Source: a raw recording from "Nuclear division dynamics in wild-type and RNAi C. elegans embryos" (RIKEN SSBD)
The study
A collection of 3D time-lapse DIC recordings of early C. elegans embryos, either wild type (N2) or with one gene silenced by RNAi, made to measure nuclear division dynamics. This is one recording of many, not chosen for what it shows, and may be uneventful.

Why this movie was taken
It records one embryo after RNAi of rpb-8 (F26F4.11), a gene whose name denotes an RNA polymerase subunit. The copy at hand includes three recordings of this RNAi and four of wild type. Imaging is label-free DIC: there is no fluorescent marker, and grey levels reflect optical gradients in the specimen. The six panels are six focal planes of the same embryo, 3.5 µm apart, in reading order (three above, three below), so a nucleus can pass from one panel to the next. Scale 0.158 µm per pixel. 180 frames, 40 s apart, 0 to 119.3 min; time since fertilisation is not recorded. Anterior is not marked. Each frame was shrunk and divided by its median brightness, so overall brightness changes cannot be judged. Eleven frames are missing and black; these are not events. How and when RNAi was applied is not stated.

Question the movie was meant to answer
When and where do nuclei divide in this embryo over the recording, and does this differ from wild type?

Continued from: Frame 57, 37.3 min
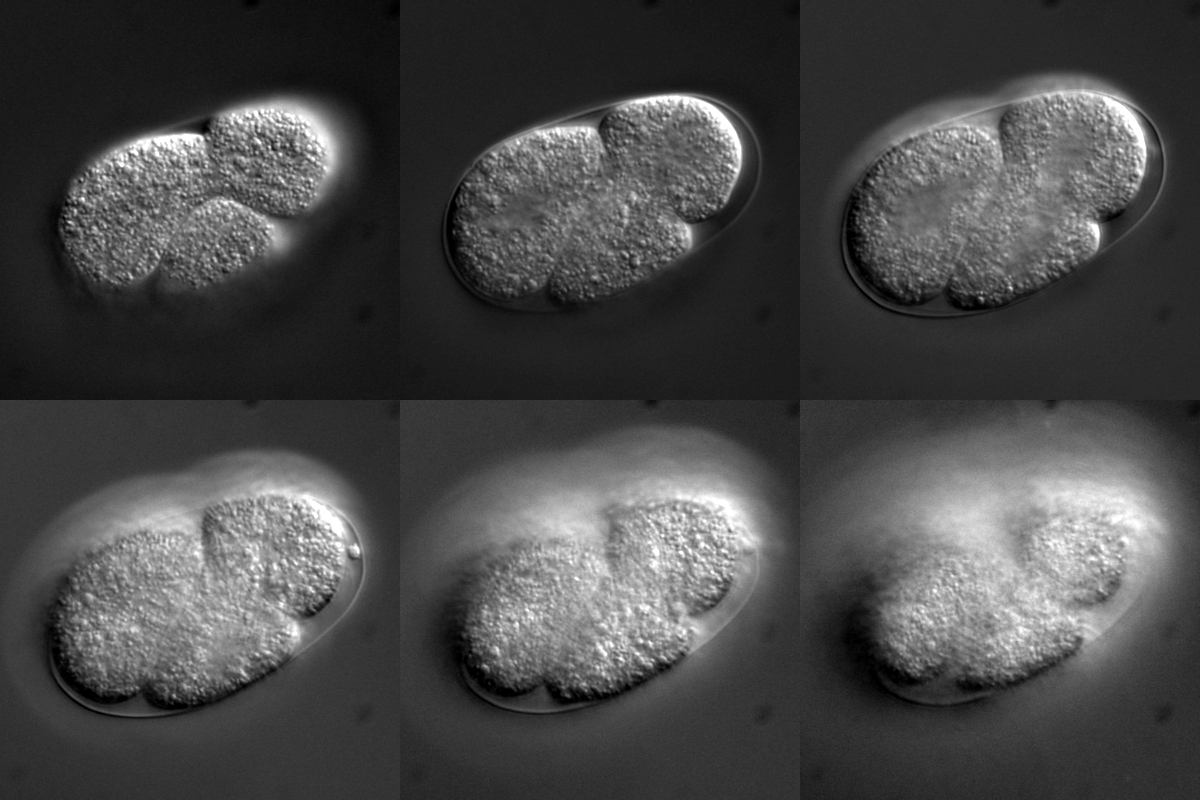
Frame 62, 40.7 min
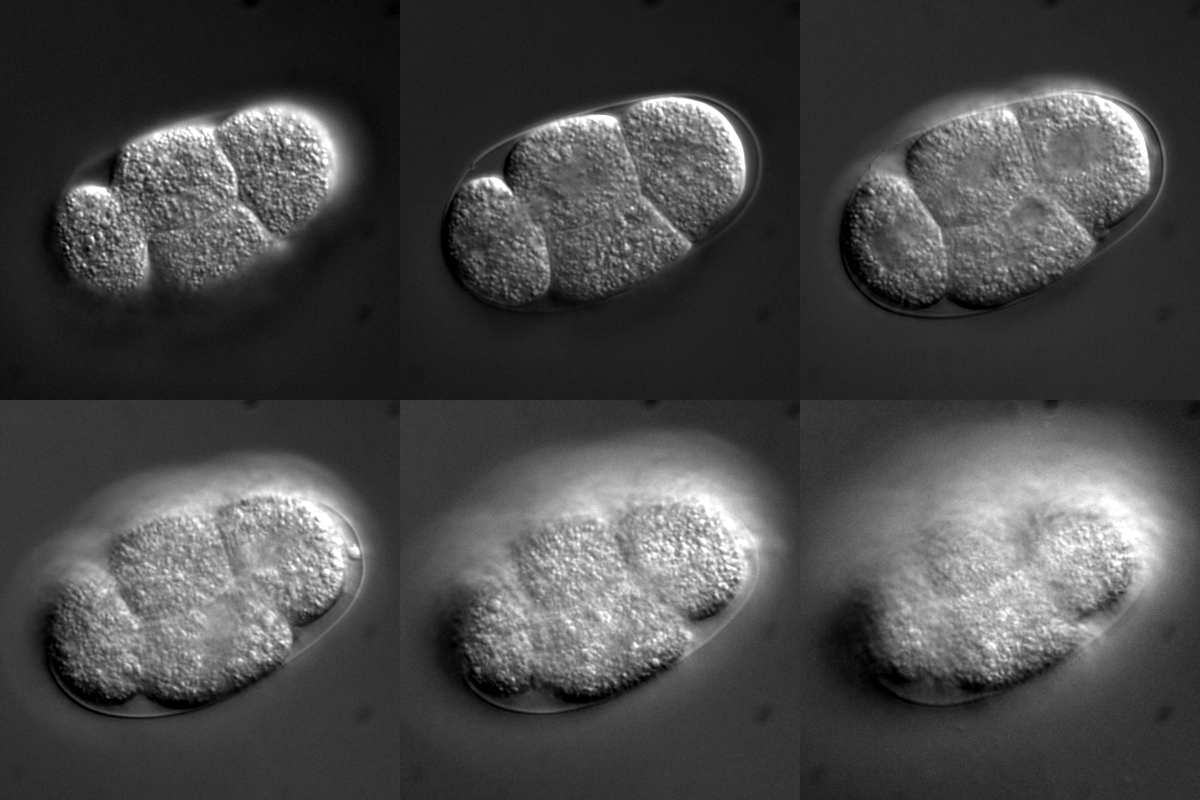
The embryo has reached the four-cell stage, as AB finishes cytokinesis and P1 divides about 3 min behind it. AB's broad bridge closes: by 39.3 min a boundary separates ABa, at the polar-body end, from ABp in most planes. Nuclei then re-form as granule-free discs, clear in ABa by 40.0 min and in ABp by 40.7 min. The AB–P1 boundary sharpens again, ruling out fusion.

P1's clearing elongates along the egg, and a furrow opens on its ventral flank at 40.0 min, probably driven by an actomyosin ring. By 40.7 min this separates posterior P2 from the presumed EMS in the upper and middle planes; deeper closure is less certain. Each contains a clearing, so chromosomes have segregated.

The resulting diamond places P2 against ABp and EMS but away from ABa, contacts that in wild type carry Notch and Wnt signals. Layout and asynchrony look broadly normal. Zygotic transcription normally starts around now, so later cycles test rpb-8 loss more directly.

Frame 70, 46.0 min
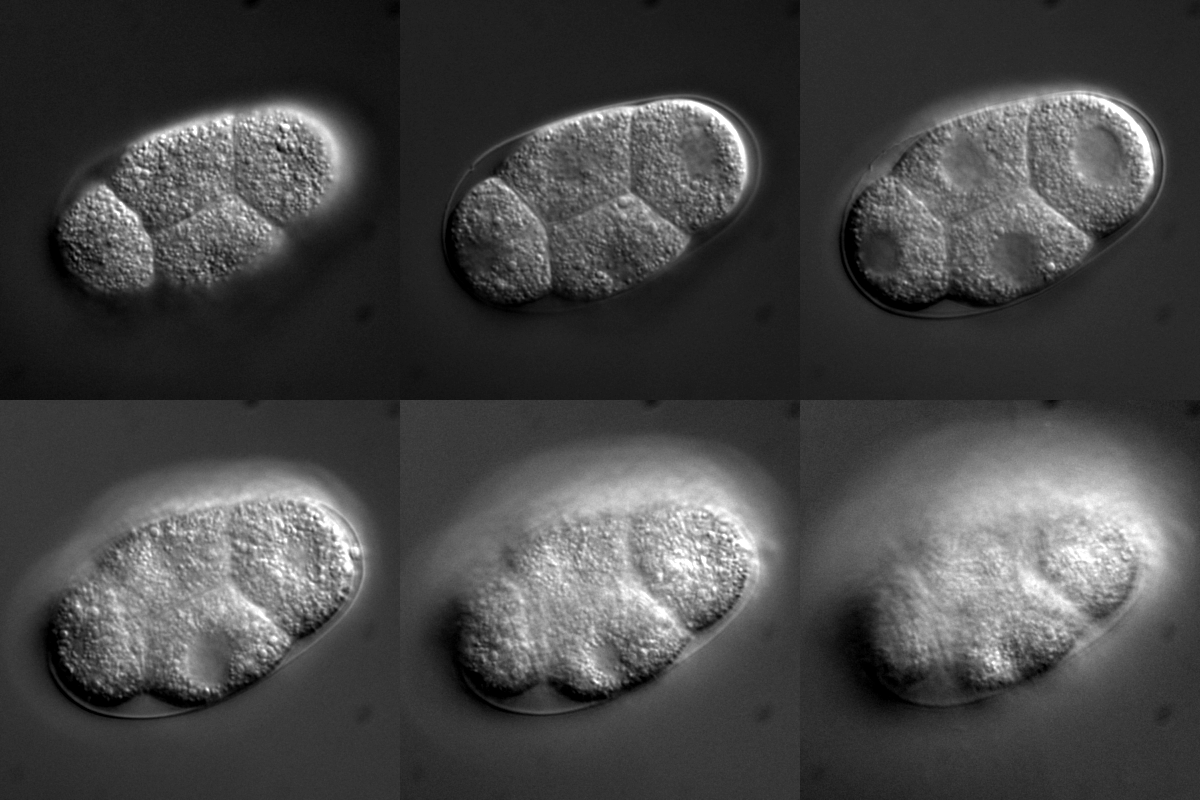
All four cells are now in interphase, rebuilding their nuclei between divisions and packing into a compact diamond. ABa's disc is sharp by about 44 min. By 46.0 min ABp, EMS and P2 also show granule-free discs in the middle plane, consistent with nuclear import and chromatin decondensation. ABa's nucleus looks largest and P2's smallest, fitting AB's head start and P2's small size, though focal depth contributes. ABp's nucleus leaves the corner where its cell meets ABa and EMS for a deeper, more central position, probably by microtubule-dependent centring.

The rounded post-mitotic cells flatten against their neighbours: EMS spreads back over P2, narrowing the ventral gap, while boundaries straighten into three-way junctions. Falling cortical tension and E-cadherin adhesion probably drive this. The EMS–P2 boundary persists, supporting completed cytokinesis, and a small dorsal cleft remains between ABp and P2.

No cell visibly re-enters mitosis. Nuclear reassembly succeeds despite rpb-8 RNAi, but DIC cannot show whether transcription starts; the next cycle lengths are more informative.

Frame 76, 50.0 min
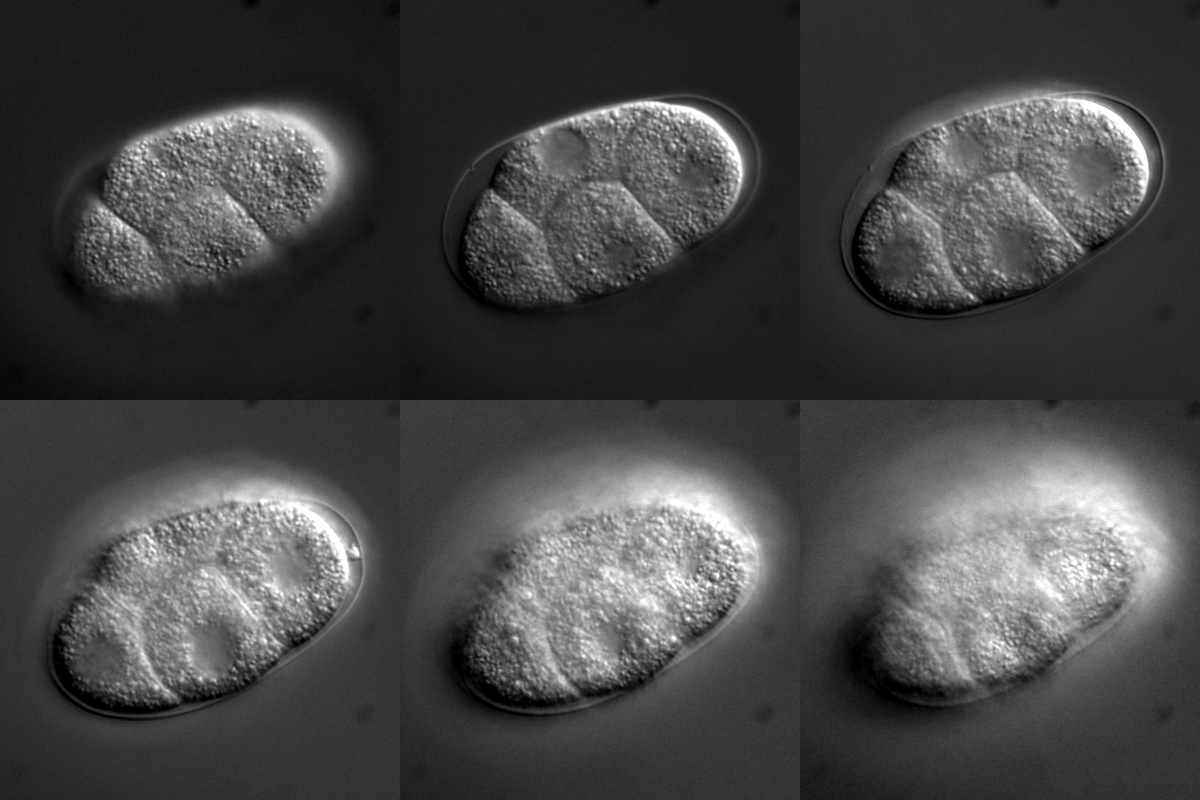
The four cells stay in interphase or early prophase while they compact, turning loosely joined blastomeres into a tightly fitted cluster. P2 and ABp press together and close the dorsal cleft, mostly by 47.3–48 min. P2 then lies more dorsally, with a long oblique contact against ABp, while ABp domes ventrally between ABa and EMS and the ABa–EMS contact shortens. Cadherin adhesion and low cortical tension probably drive this. The fading ABa–EMS boundary near the upper surface probably reflects tilting, as it persists deeper.

EMS's nucleus becomes clearest one plane higher, while P2's appears more strongly a plane deeper; the opposite shifts argue against simple focus drift and suggest cell rearrangement or a slight roll.

ABa's disc is smaller and less sharply bounded by 50.0 min, perhaps approaching envelope breakdown, but ABp, EMS and P2 still exclude granules. With AB's breakdown near 33 min, its daughters' cycle has lasted about 17 min so far, which shows no gross delay after rpb-8 RNAi.

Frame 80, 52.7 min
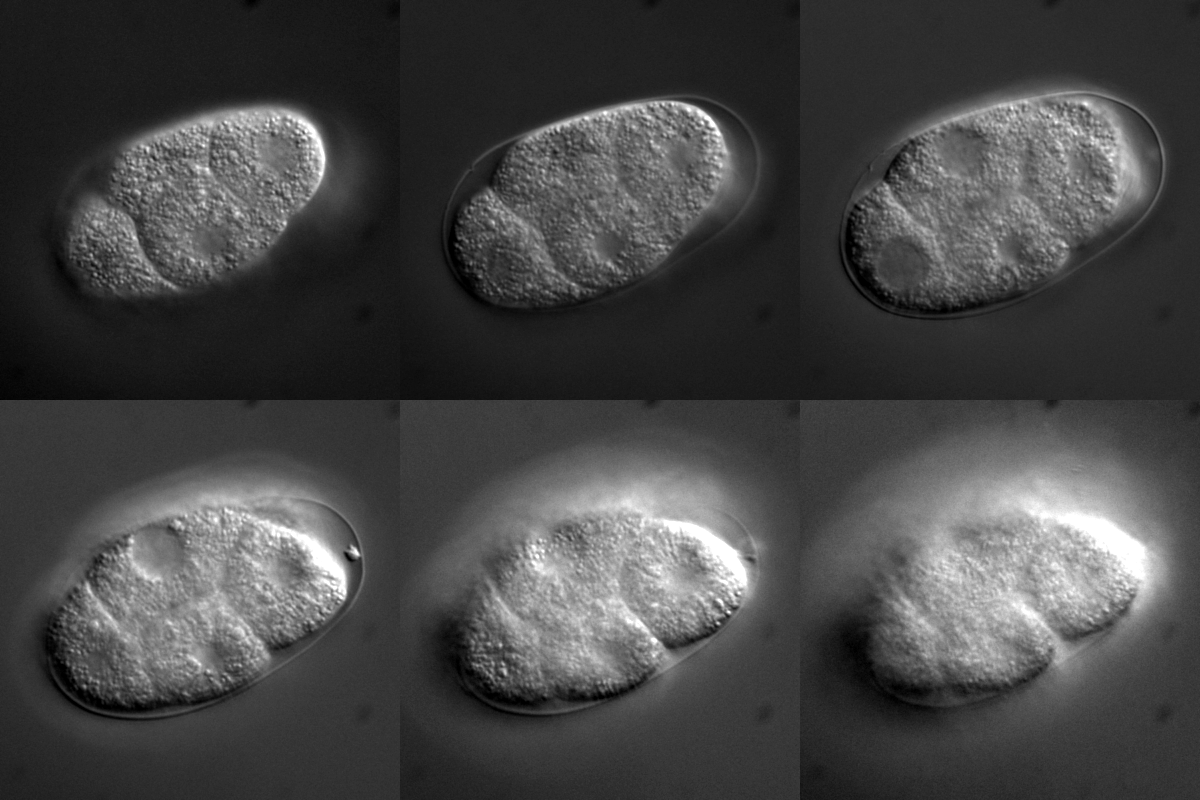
The embryo is rolling about its long axis inside the eggshell, probably as the AB daughters enter mitosis. EMS's sharp nucleus passes from the second plane to the fourth, while the clearing in ABp rises from the deeper planes to the upper three. These opposite shifts inside an unchanged eggshell outline favour rotation over focus drift, reversing the slight tilt noted at 50.0 min. Ventral EMS therefore turns deeper and dorsal ABp shallower, and the ABp–EMS boundary fades as it tilts. In other mounted embryos, such a roll accompanies left–right elongation of the AB daughters' spindles.

ABa rounds up and withdraws from the anterior shell, mostly from 52.0 min, and a cleft opens between it and ABp. Its clearing, diffuse and spread over most planes by 52.7 min, suggests nuclear breakdown and perhaps a spindle along the viewing axis, but anaphase is unproven. ABp's clearing also spans several planes, so its state is uncertain and it may be entering mitosis too. EMS and P2 keep distinct nuclear discs. The AB daughters thus probably lead, without gross delay after rpb-8 RNAi.

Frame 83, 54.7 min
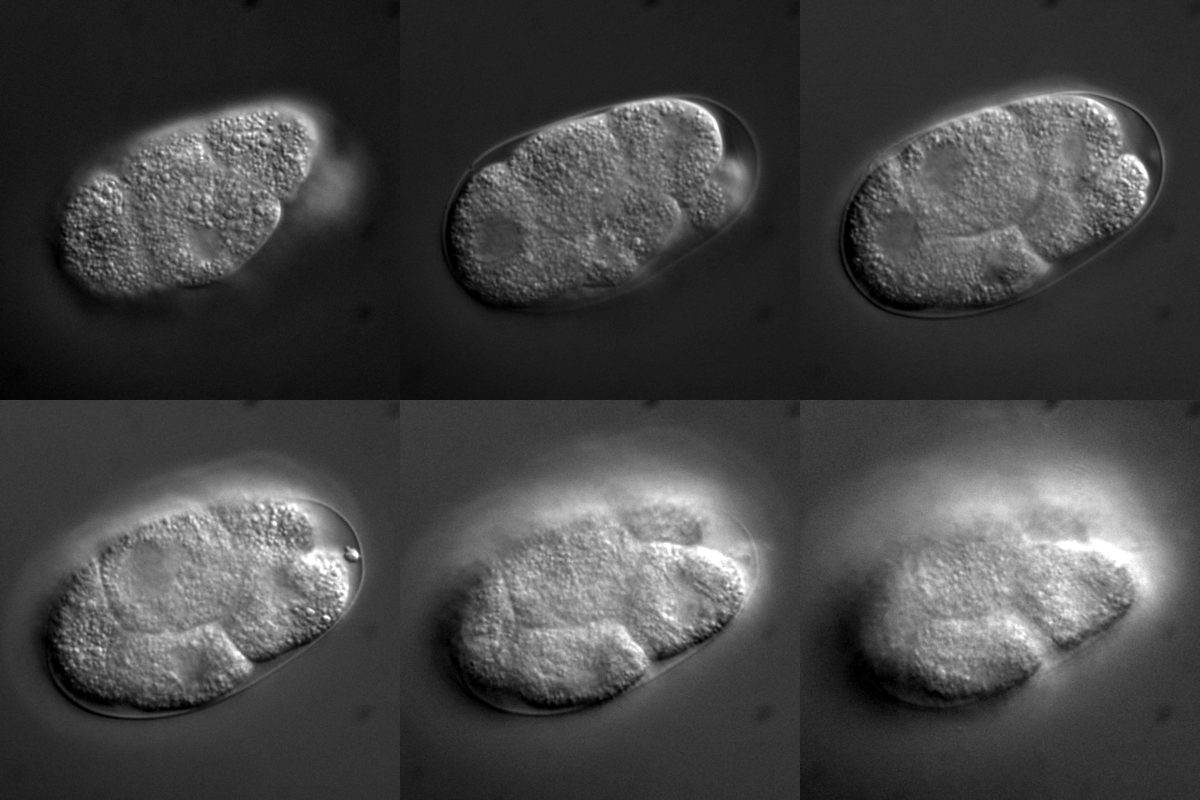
Both AB daughters are dividing, while EMS and P2 wait. A notch appears near ABa's anterior face by 53.3 min and becomes a deep cleft by 54.7 min, leaving one daughter nearer the upper planes and the other deeper and further toward the anterior. This confirms the suspected spindle along the viewing axis, now skewed. In wild type, AB daughters divide left–right with a chiral skew, but its handedness cannot be read here because the viewing side is unknown.

ABp's column of clearing at 52.7 min becomes separate upper and deeper clearings by 54.7 min. This suggests segregation on a similar axis and nearly in step with ABa, though a furrow parallel to the focal planes would be hard to see. The shared timing and orientation fit sister cells that inherited the same cell-cycle state.

EMS rounds up against ABp but keeps a softer disc, and P2 keeps a clear one, so neither has visibly divided. AB-lineage cells still lead, about 16 min after AB's own furrow, despite rpb-8 RNAi.

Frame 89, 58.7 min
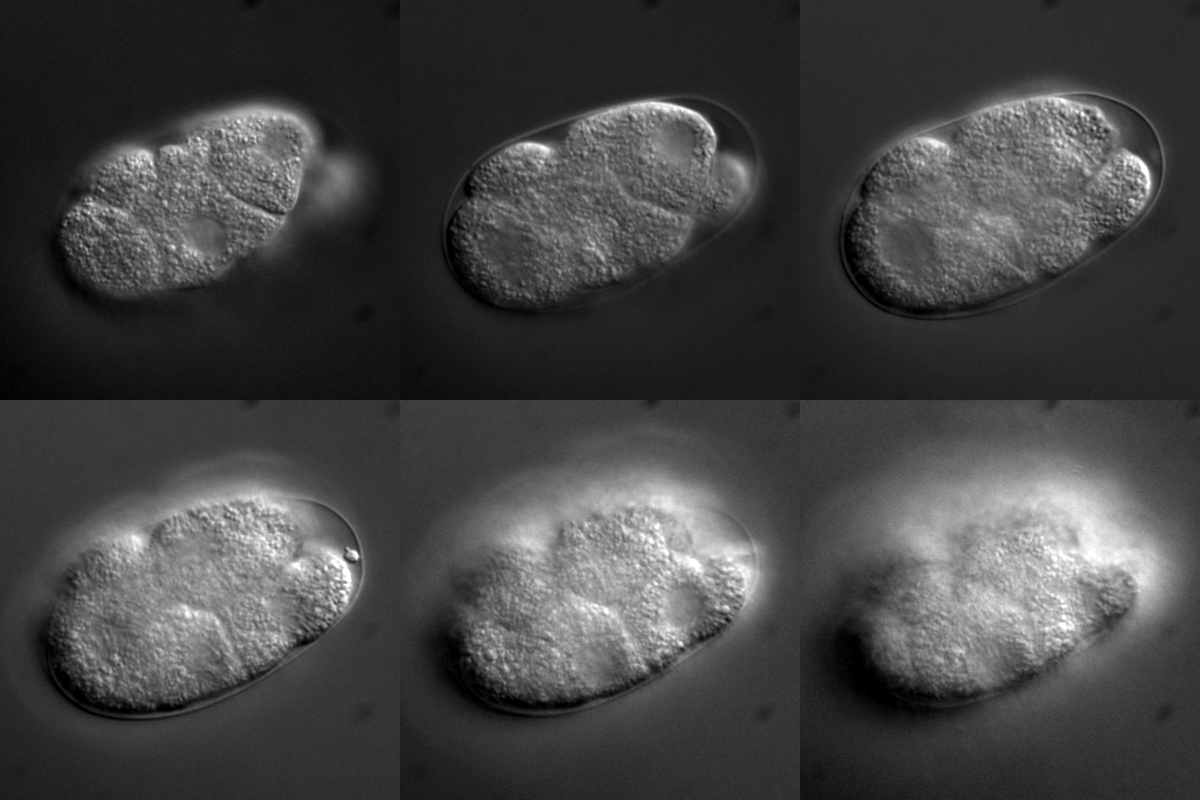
EMS is now dividing along the egg's long axis, about 4 min after the AB daughters. Its soft nuclear disc fades between about 55.3 and 57.3 min, probably as the envelope breaks down. A notch opens on its free ventral flank at 58.0 min and is deep in nearly all planes by 58.7 min, with a broad bridge still inside. The lobe beside P2 should become E and the anterior one MS. In wild type, Wnt and Src signals from P2 orient this spindle, so that contact probably works here.

ABa's daughters, and probably ABp's, rebuild nuclei at upper and deeper levels, confirming that segregation succeeded. P2 keeps a nuclear disc and lags, as in wild type.

The order AB daughters, EMS, then P2 looks normal despite rpb-8 RNAi. E's later behaviour is a stronger test: E's daughters normally have a much longer cycle than MS's, whereas embryos that fail to make gut divide them early and do not start gastrulation (PMC4152275), and gastrulation needs zygotic transcription (PMC4991786).

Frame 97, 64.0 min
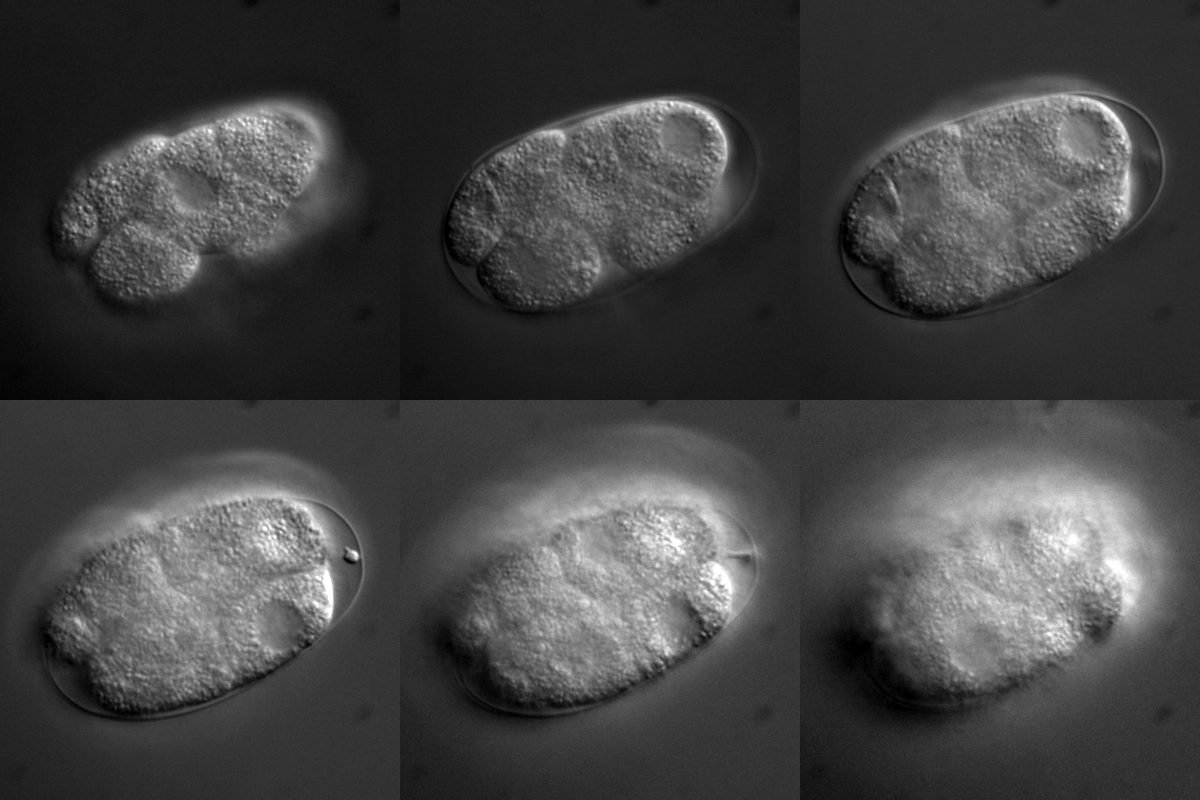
P2 has divided, bringing the embryo to the presumed eight-cell stage: two daughters each of ABa and ABp, plus MS, E, C and P3. The EMS furrow deepens first and its ventral notch then shallows as the daughters flatten together, while P2's nuclear disc softens at 60.6–61.3 min, probably entering mitosis. Between 61.3 and 63.3 min a new cleft opens on P2's free dorsal-posterior surface. A large, rounded cell, probably C, now bulges dorsally, and a smaller one, probably P3, lies at the posterior tip beside E. In wild type, PAR polarity makes this division unequal and keeps germline factors in P3, with P3 placed toward E, as here.

P2 follows EMS by about 4–5 min, so lineage order remains broadly normal despite rpb-8 RNAi. The deeper ABa daughter draws back from the anterior shell, and its cleft with its sister narrows, probably through post-mitotic adhesion. Sharp nuclei in both ABa daughters show they are in interphase; E's nucleus is also probably rebuilding.

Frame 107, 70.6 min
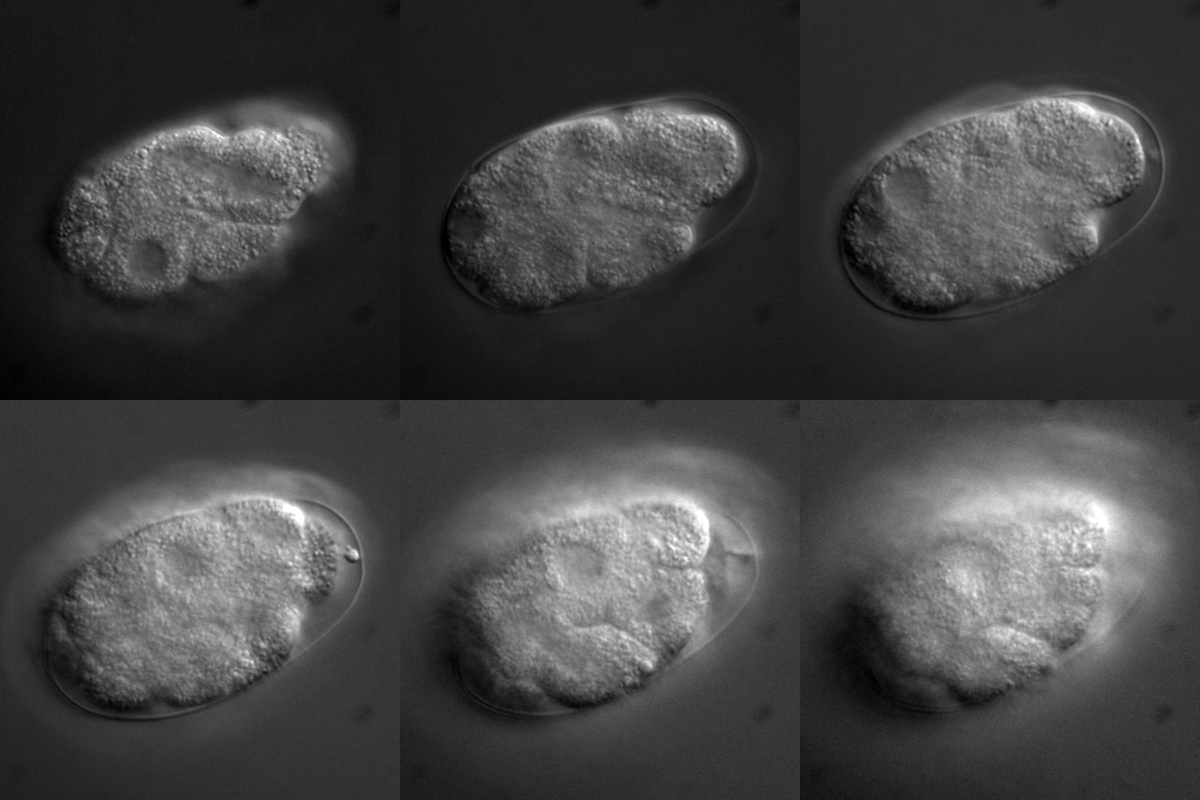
The four AB granddaughters are dividing nearly together, taking the embryo from eight cells toward twelve. Until about 67–68 min their nuclei remain granule-free discs. The nucleus in the upper ABp daughter then gives way to a broad oval clearing by 69.3 min and a stretched band by 70.6 min, consistent with envelope breakdown and then spindle elongation. Between 69.3 and 70.6 min, new clefts open across the anterior cells at upper and deeper levels, and a curved boundary appears in the deeper dorsal ABp territory. Cytokinesis is therefore under way in both AB branches, though closure and each daughter's identity remain uncertain.

C flattens against its neighbours, and its nucleus becomes a sharp disc by 70.6 min. Discs persist in presumed E and MS, so these cells have not entered mitosis.

AB furrows recur about 16–17 min after the previous round, so neither delay nor loss of lineage asynchrony is obvious after rpb-8 RNAi. Because maternal products can probably support this cycle, E's timing and ingression remain the better tests.

